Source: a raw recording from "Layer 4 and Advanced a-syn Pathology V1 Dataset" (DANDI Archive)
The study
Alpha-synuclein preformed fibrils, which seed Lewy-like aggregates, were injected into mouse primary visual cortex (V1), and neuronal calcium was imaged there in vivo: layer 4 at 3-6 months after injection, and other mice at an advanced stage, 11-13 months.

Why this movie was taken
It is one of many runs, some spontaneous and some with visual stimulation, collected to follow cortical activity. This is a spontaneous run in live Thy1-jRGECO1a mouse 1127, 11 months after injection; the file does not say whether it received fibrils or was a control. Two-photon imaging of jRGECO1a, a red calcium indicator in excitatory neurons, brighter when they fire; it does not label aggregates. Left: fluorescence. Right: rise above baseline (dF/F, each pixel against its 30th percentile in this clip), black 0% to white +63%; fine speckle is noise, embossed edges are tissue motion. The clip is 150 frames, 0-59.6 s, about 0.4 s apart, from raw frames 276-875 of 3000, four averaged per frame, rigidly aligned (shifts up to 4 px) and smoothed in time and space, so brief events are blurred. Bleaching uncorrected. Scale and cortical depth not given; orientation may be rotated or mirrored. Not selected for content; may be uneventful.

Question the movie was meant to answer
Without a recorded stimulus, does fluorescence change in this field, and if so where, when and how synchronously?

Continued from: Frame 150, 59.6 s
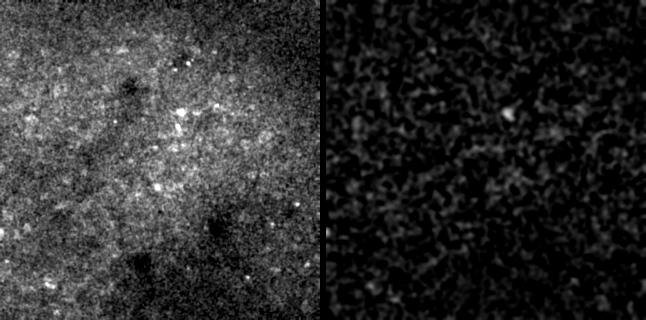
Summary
Excitatory neurons in this V1 field carry jRGECO1a, which brightens when spikes admit calcium and fades as calcium is cleared. Their signal reaches us as a neuropil haze of mixed axons and dendrites, bright puncta and few distinct cell bodies. For 15 s the network is mostly quiet, with field-wide lifts of 3-4% around 2.4, 5.2 and 9.2 s. From 15.2 s the neuropil brightens everywhere at once, peaks about 21% above baseline at 16.0 s, ebbs, peaks again at 20.0 s (14-15%), returns to baseline at 21.2 s and pulses once more at 22.8 s (12%). Scattered small structures brighten with the onset, then separate as the brain moves; the punctum just below centre leaves the plane from 17.2 s and is back by 24.8 s. The field is quietest from about 26 to 32 s. A weaker rise, about 4%, peaks at 32.8 s. An upper-left structure brightens at 9.2, 33.2 and, most strongly, 47.6 s, and the clip ends with one punctum raised. The large neuropil pulses are probably shared calcium activity; many of the single spots are probably displaced tissue.

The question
Yes, fluorescence changes without a recorded stimulus. The largest change is synchronous and field-wide: the neuropil rises from 15.2 to 16.0 s in every part of the field, with further peaks at 20.0 and 22.8 s. It falls by about 15% between 20.0 and 21.2 s with little change in fine structure, and persistent puncta do not scale with it, so neither movement nor illumination explains it well. Movement does accompany it, and the smaller rises, including 32.8 s, cannot be separated from movement. Individual small structures rise singly or in groups, and for most of them firing is not established. The upper-left structure, which brightens three times while its surroundings hold, is the best candidate for one neuron's calcium. Sparse spikes may go undetected. With treatment unknown, nothing here bears on alpha-synuclein.

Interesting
1. The neuropil pulses begin together with a displacement of the tissue, yet the haze has halved by 18.4 s while the tissue is still displaced. The mouse may have moved or become aroused, which would both shift the brain and activate V1. I am fairly confident the haze is calcium, less so of its cause. Running and pupil records, and a calcium-independent reference label, would test it.

2. Structures left of the lowest gap and right of the large gap, and less closely one at the left edge, tend to brighten with small haze rises between 32 and 47 s. They may be a co-active group, or structures brought into focus by movement that comes with activity. A z-stack would help decide; depth shifts of a few microns change the brightness of bouton-sized structures strongly (PMC7318612).

3. Several compact puncta, including the pair above centre, persist from start to end. They may be lysosomal sensor, as reported in Thy1-jRGECO1a mice (PMC6181368), or lipofuscin rather than active boutons. Their persistence is clear, their identity a guess. Emission spectra, unlabelled littermates and LAMP1 staining would help.

